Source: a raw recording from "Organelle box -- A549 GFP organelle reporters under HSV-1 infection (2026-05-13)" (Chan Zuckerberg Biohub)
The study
Live A549 human lung adenocarcinoma cells, each well carrying one GFP-tagged organelle marker, are filmed uninfected or with mCherry-tagged herpes simplex virus 1 (HSV-1) at MOI 3. The collection pairs organelle reporters with label-free phase images, a nuclear stain and a viral signal.

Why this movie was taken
It is one of 16 fields of the infected condition for this marker (well B2); nine uninfected fields (well A2) are the control. It was not chosen for what it shows and may be uneventful. Four panels show one field: top left, GFP-GOLGA2 (Golgi apparatus marker), a maximum projection that may not span the cells' whole depth; top right, phase reconstructed from brightfield, one plane; bottom left, the virus's mCherry, which fills infected cells, one plane; bottom right, Hoechst (DNA), one plane. Spinning-disk confocal, 0.352 µm per pixel. Only 8 frames, at 0, 3, 6, 9, 12, 15, 18 and 21 h after virus was added, so cells can move, divide or detach unseen between frames. Fluorescence has fixed contrast and gamma 0.7; the brightest parts can saturate. Bleaching, drift and focus are uncorrected. Fields of one well may overlap and are not independent replicates.

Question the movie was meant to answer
Do the Golgi marker, the cells' shape, the nuclei and the viral signal change over 21 h after virus addition, and if so, when and in which cells?

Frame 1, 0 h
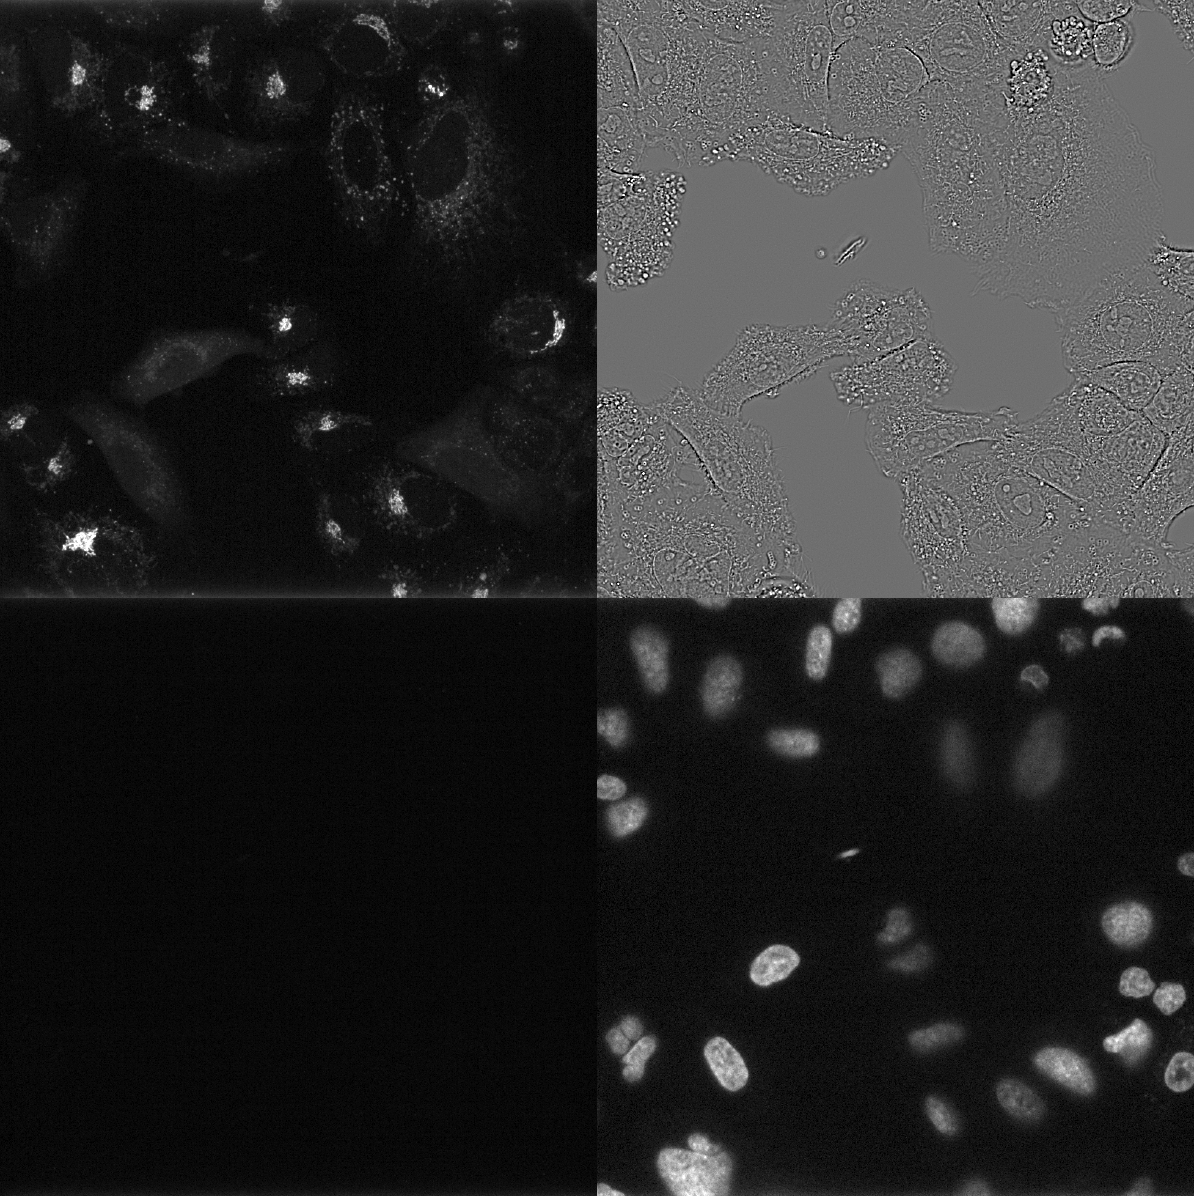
These A549 lung carcinoma cells form a patchy sheet, and each Golgi is reported by GFP-GOLGA2 (GM130), a matrix protein of the cis-Golgi that helps tether incoming vesicles and link stacks. In interphase cells, dynein and microtubules normally gather those stacks into a ribbon beside the nucleus. HSV-1 uses the same microtubules to carry capsids to the nucleus, where it transcribes and replicates its DNA; later, its particles acquire their envelope from trans-Golgi and endosomal membranes. In other work, infection often disperses the Golgi, so the test is whether that follows mCherry expression here.

At 0 h no cell shows mCherry above background, as expected before viral genes have been expressed; this does not tell us which cells virus has reached. Most marked cells hold a compact juxtanuclear Golgi, and one has a ribbon curved along its nucleus. The population is already mixed, though: two very large, flat cells carry scattered puncta around dim nuclei, and several elongated cells show mostly diffuse GFP, probably from marker not bound to Golgi membranes. Some nuclei are lobed or clustered, and a few rounded, granular cells with shrunken or crescent-shaped DNA are probably dying. These features are the baseline and cannot reasonably be blamed on viral replication.

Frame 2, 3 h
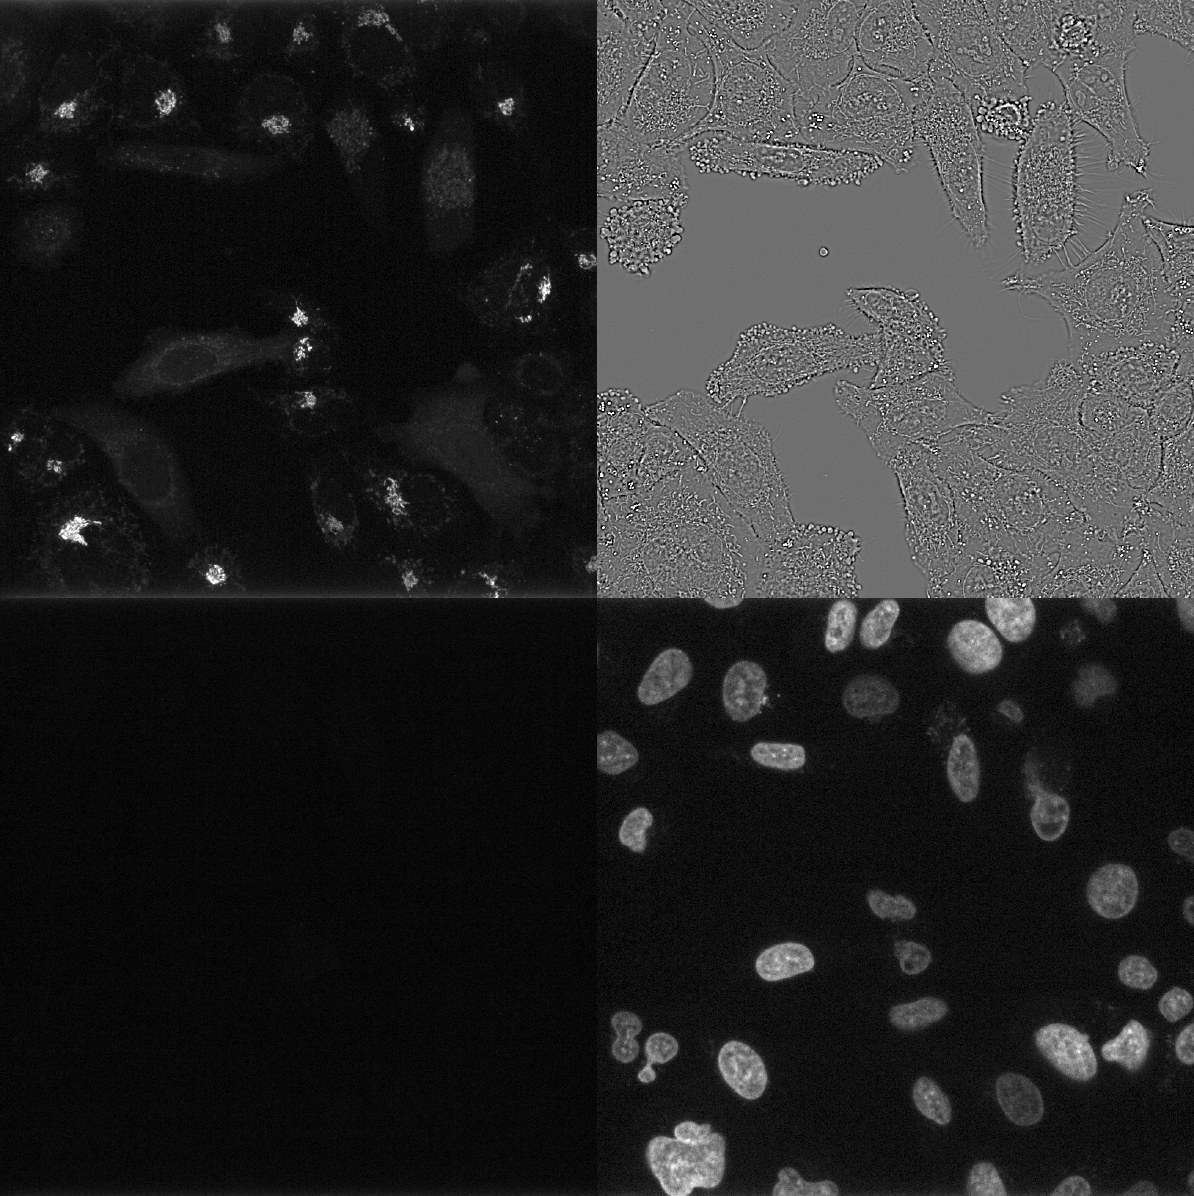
Viral expression is just reaching the detection limit at 3 h. The central cell of a small stacked trio carries a trace of mCherry, far too weak to stand out at ordinary contrast, and one newly narrowed cell may carry a fainter one; every other cell is dark. In other work, HSV-1 expresses its earliest genes within this time, so a dark cell may already be infected.

Nuclei look crisper largely because focus improved, but two now contain rounded DNA-poor cavities: the one in the mCherry-trace cell and one in a contracted cell. That is consistent with early viral replication compartments displacing host chromatin, although the blurred 0 h view cannot show when they formed.

The clearest shape change is loss of spreading in the two large flat cells. Narrow cells now occupy their positions, one trailing long retraction fibres over the substrate it has left, and their scattered GM130 puncta have given way to fine, grainy or diffuse GFP. If these are the same cells, as the fibres suggest, actomyosin has probably pulled them in as adhesions released. Early viral effects, stress or ordinary motility could each explain that.

Most other marked cells keep a compact Golgi beside the nucleus; the curved ribbon now appears as separate patches around its nucleus, probably from ordinary remodelling or rotation. Neighbours have also moved into some bare substrate.

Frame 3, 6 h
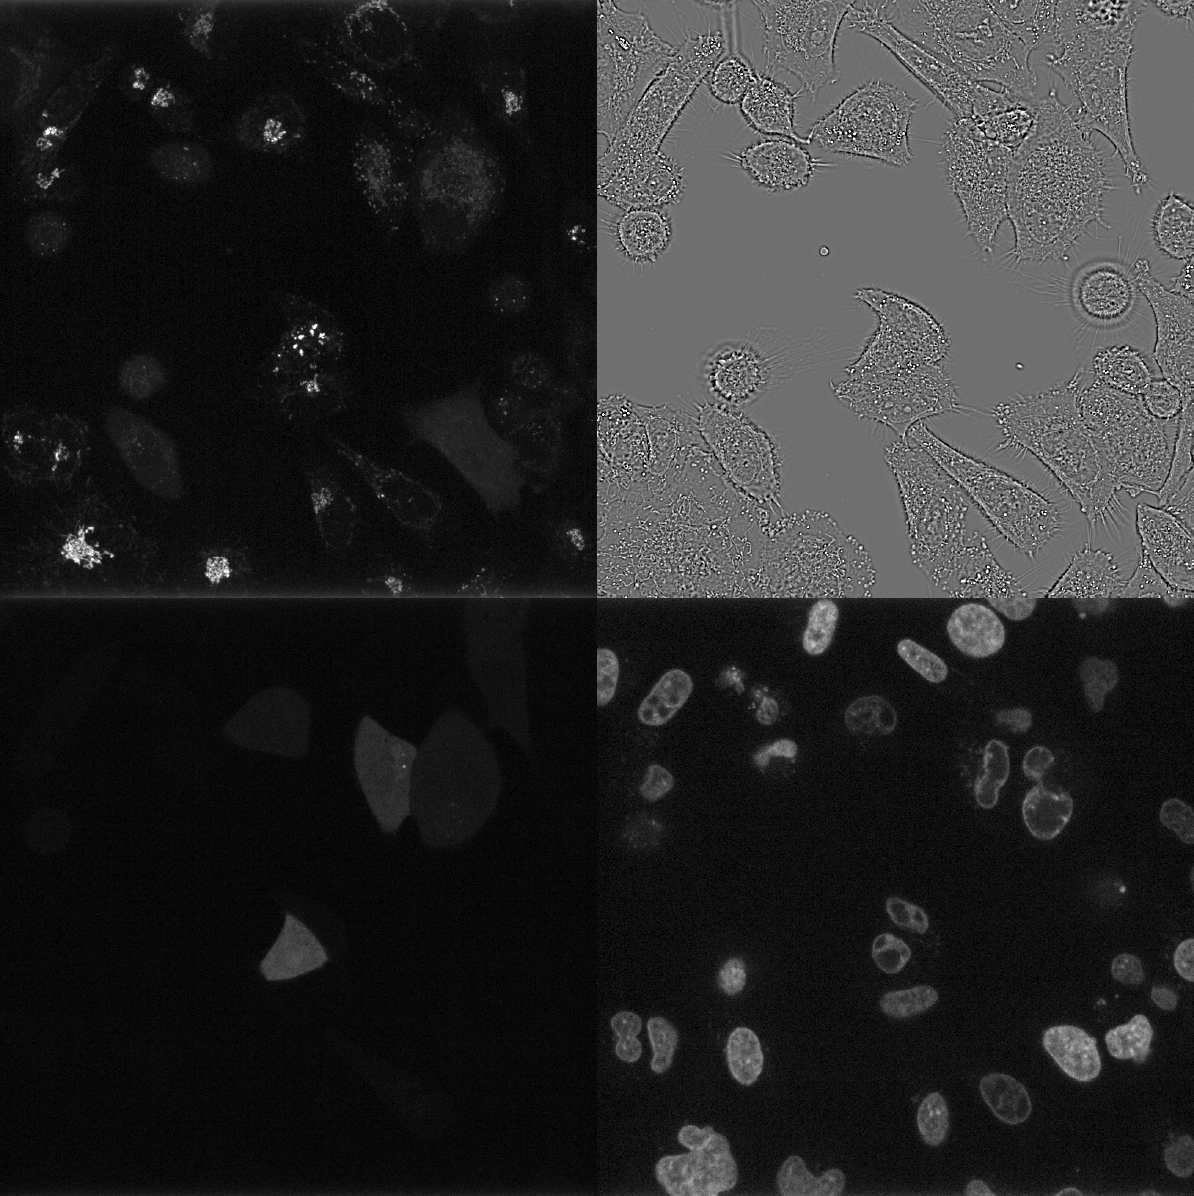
Viral gene expression has now become plain, and it is strongly uneven between neighbours. Five cells show clear mCherry, the brightest being the one with the trace at 3 h, and a few others a faint signal, probably because virus entered or began expressing at different times or doses.

Most of the clearly positive cells' nuclei have DNA-poor cavities. In two adjoining cells, Hoechst is pushed largely to the nuclear rim, consistent with viral replication compartments displacing host chromatin; the cavities seen in two nuclei at 3 h have enlarged. Cavities also appear in the faintly positive cell beside the brightest one, so nuclear change can be visible while the reporter is still weak.

GM130 does not respond uniformly. One positive cell keeps a fairly compact Golgi, while around the brightest cell and its close neighbour two clusters have become scattered fragments. The two rim-stained cells had grainy GM130 before mCherry appeared.

The cell on retraction fibres has respread, so that contraction was reversible. Other cells have rounded, leaving fibres behind, with little or no mCherry; stress, early infection or detachment remain possible.

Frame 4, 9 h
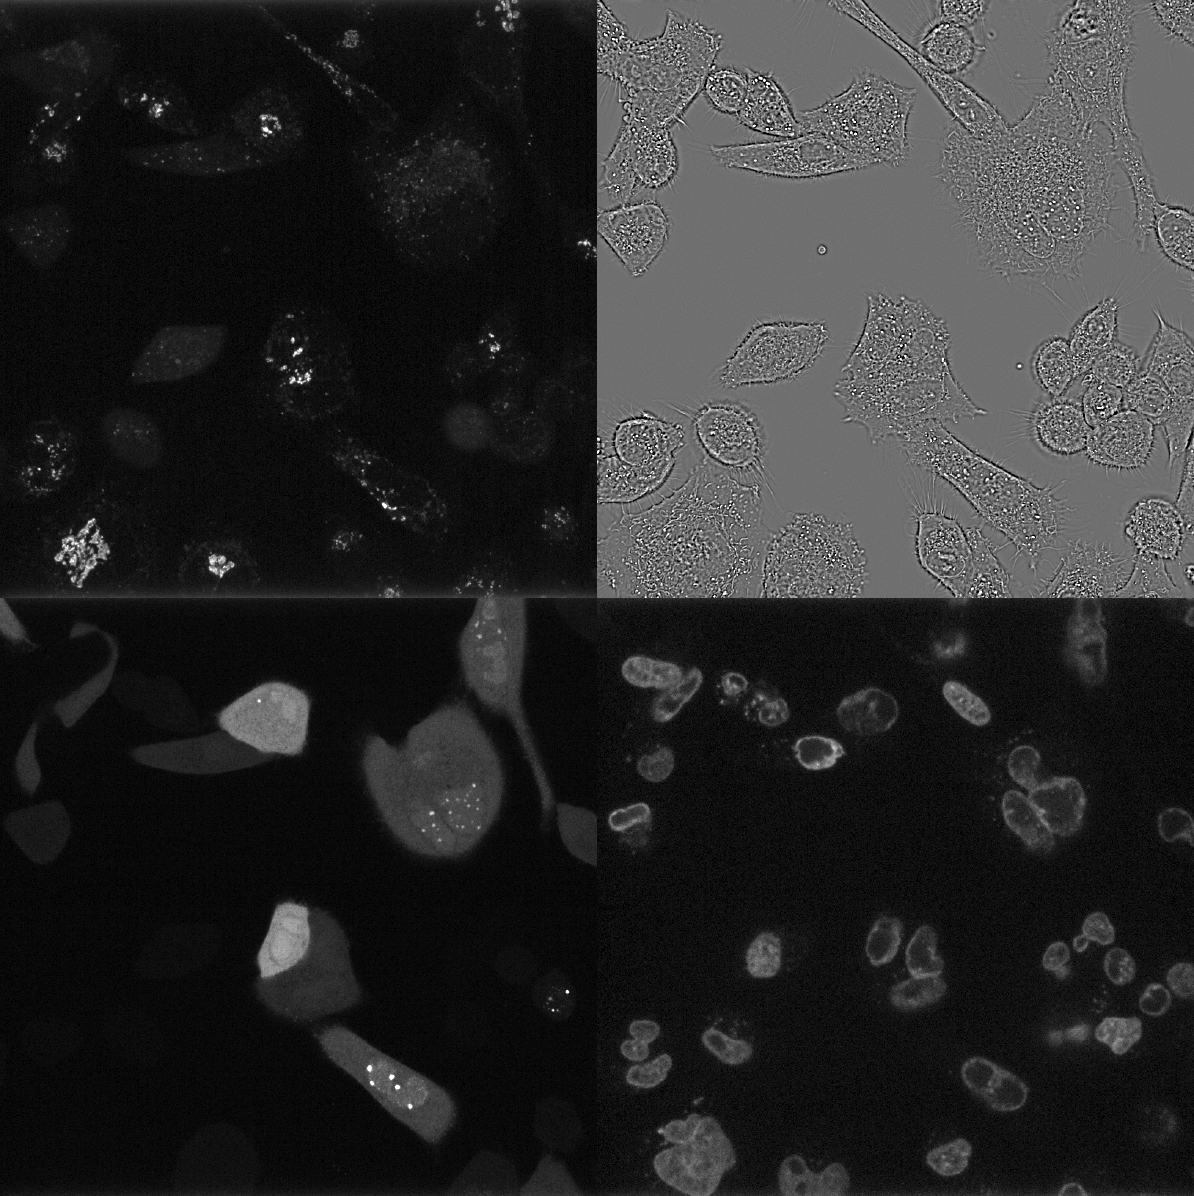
Viral expression is now rising quickly: about half the nuclei measured lie in mCherry-positive cells, against about a quarter at 6 h, and the early positives are brighter. Several nuclei show Hoechst-stained rims, so chromatin displacement is spreading too. In some cells mCherry forms bright foci over the nucleus, perhaps where viral products assemble or the reporter aggregates.

Two pairs of adjoining cells have probably fused. In the rim-stained pair, a sharp border separated brighter and dimmer mCherry at 6 h; now one evenly labelled body holds three nuclei, and their GM130 forms one field of fine puncta. In the stacked trio, the faintly positive cell and the dark cell on its far side are now one evenly labelled body with two touching nuclei and no internal border. HSV-1 glycoproteins can drive such fusion, though the moments of merging were missed. The brightest cell, lying between those two, keeps a sharp border with the merged body, so contact with a fusing neighbour is not enough.

GM130 is scattered in the newly positive elongated cell, but the intensely positive polygonal cell still has a compact Golgi: reporter level does not predict dispersal. Several rounded cells have respread, while a weakly positive group has contracted into a cluster.

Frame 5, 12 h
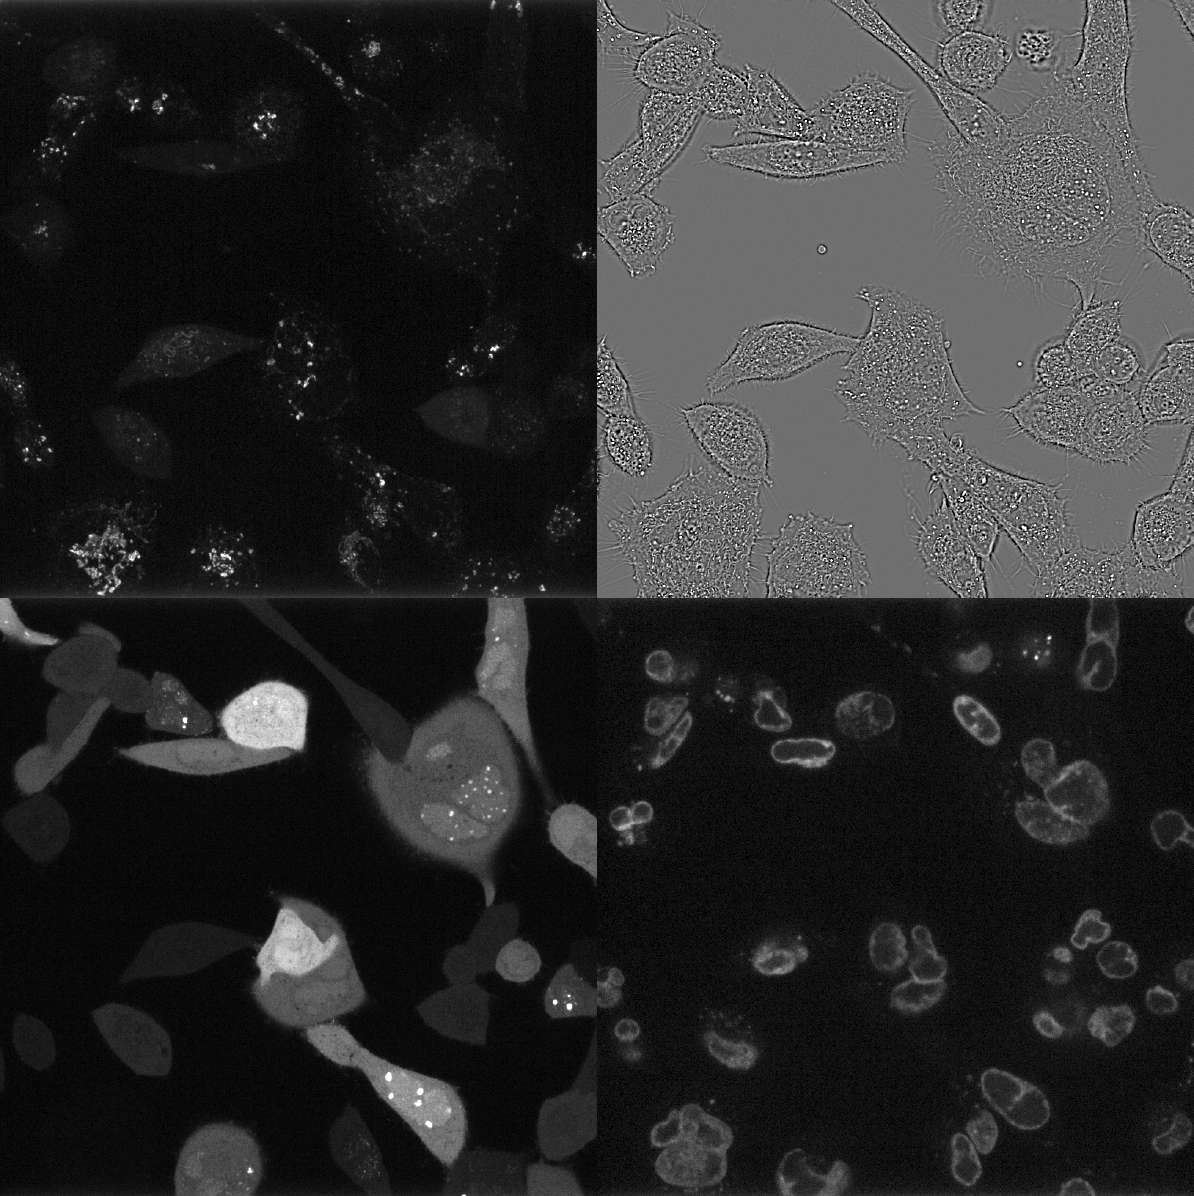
Viral expression has become nearly field-wide, but timing and level still differ sharply between neighbours. Most cells dark at 9 h are now at least weakly mCherry-positive, and earlier positives are brighter. More nuclei have Hoechst-stained rims around DNA-poor interiors, consistent with growing replication compartments.

The Golgi is now coming apart more widely. In the central bright cell and its merged neighbour, GM130 has gone from coarse clumps to scattered puncta, and a compact Golgi in a newly bright cell has loosened into fragments. The large multilobed cell's dense Golgi is also spreading, with thin strands reaching outward. Its mCherry is barely above background, yet hollow, rim-stained spaces have opened in its nuclear lobes since 9 h, so early infection now explains its Golgi change better than uninfected remodelling. The brightest polygonal cell still keeps a juxtanuclear cluster, now in separate clumps. Two positive cells run the other way: one lying along the polygonal cell and one at the sheet's edge had only diffuse GFP with a few puncta at 9 h, and each now has a small GM130 cluster.

In the fused three-nucleus body, mCherry is enriched within nuclei and its foci lie inside them, favouring nuclear assemblies. It has extended a process toward the cell cluster, but its border with the weakly positive spindle cell remains sharp, so fusion is still selective.

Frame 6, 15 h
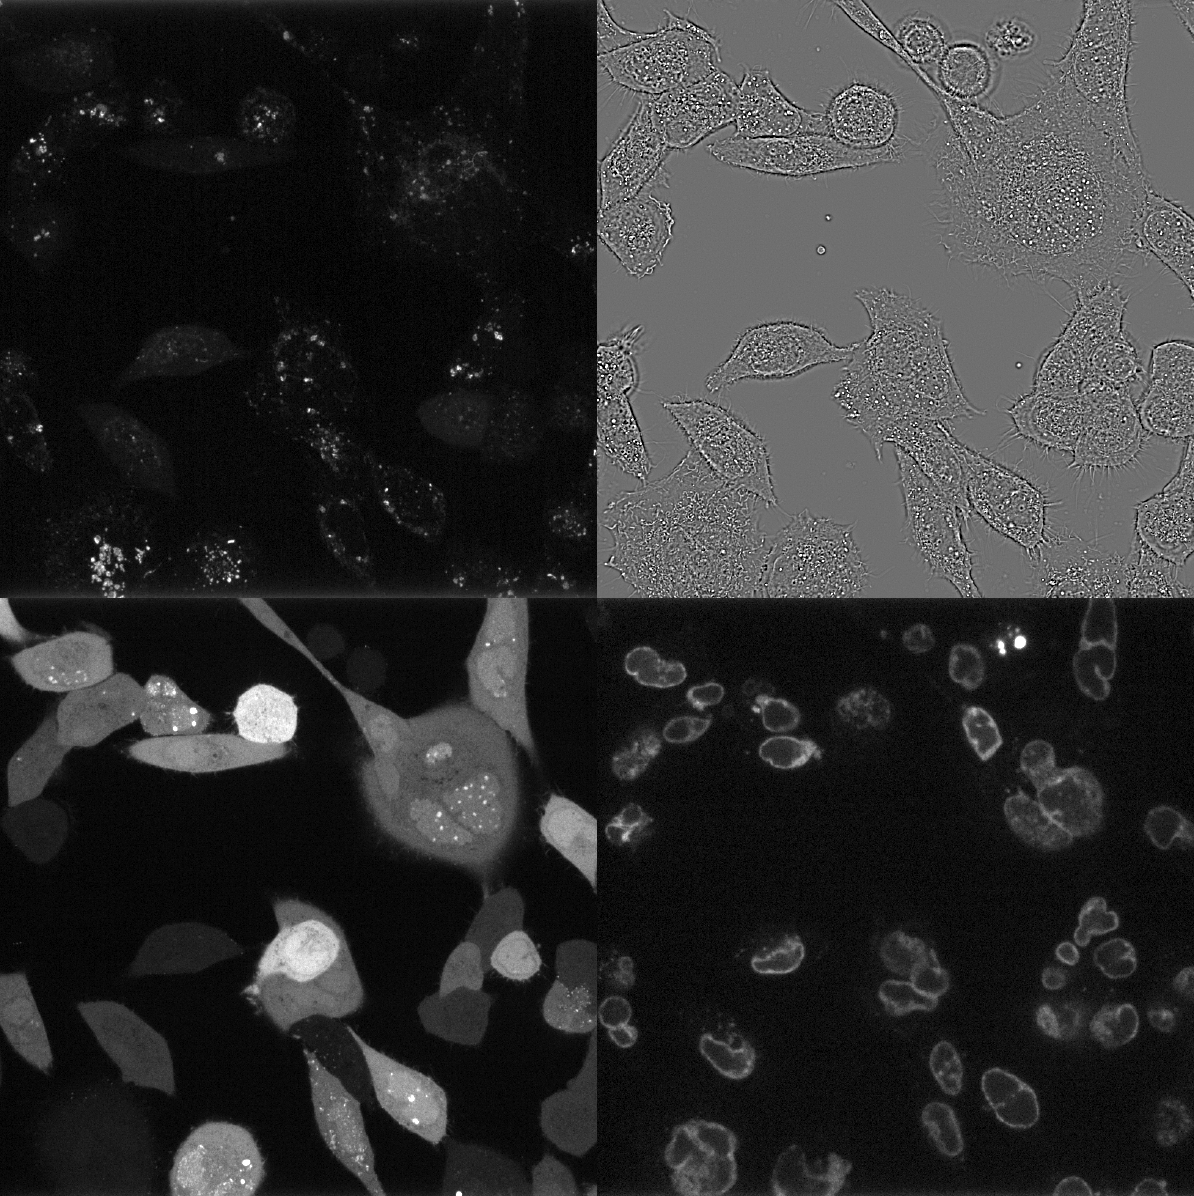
Late infection is now changing cell architecture as well as raising reporter levels. The brightest polygonal cell has rounded up on short adhesive fibres, and its Golgi clumps have become smaller pieces. They reach only about as far from their centre as at 12 h, roughly 4 µm; they look widespread mainly because the cell has shrunk around them, so rounding may explain much of the new arrangement. The central bright cell has also drawn in around its nucleus yet keeps its sharp border.

The spindle cell beside the three-nucleus body has brightened to nearly the same level, and the border between them has faded. It may have joined the syncytium, but rising expression of its own could look similar, and it keeps its outline.

The cells grouped beside the polygonal cell have caught up in mCherry, with bright foci in several and more Hoechst-stained rims. The multilobed cell is still dim but now clearly above background, and its nuclear lobes are hollow and rim-stained. Its Golgi has lost most of its strands and split into clumps, so fragmentation is accompanying the onset of viral expression there, though that order alone does not prove cause.

One granular, rounded cell without detectable mCherry shows intensely bright, condensed DNA fragments, much larger than the specks at 12 h. It is probably dying by apoptosis, as some granular cells already were at 0 h.

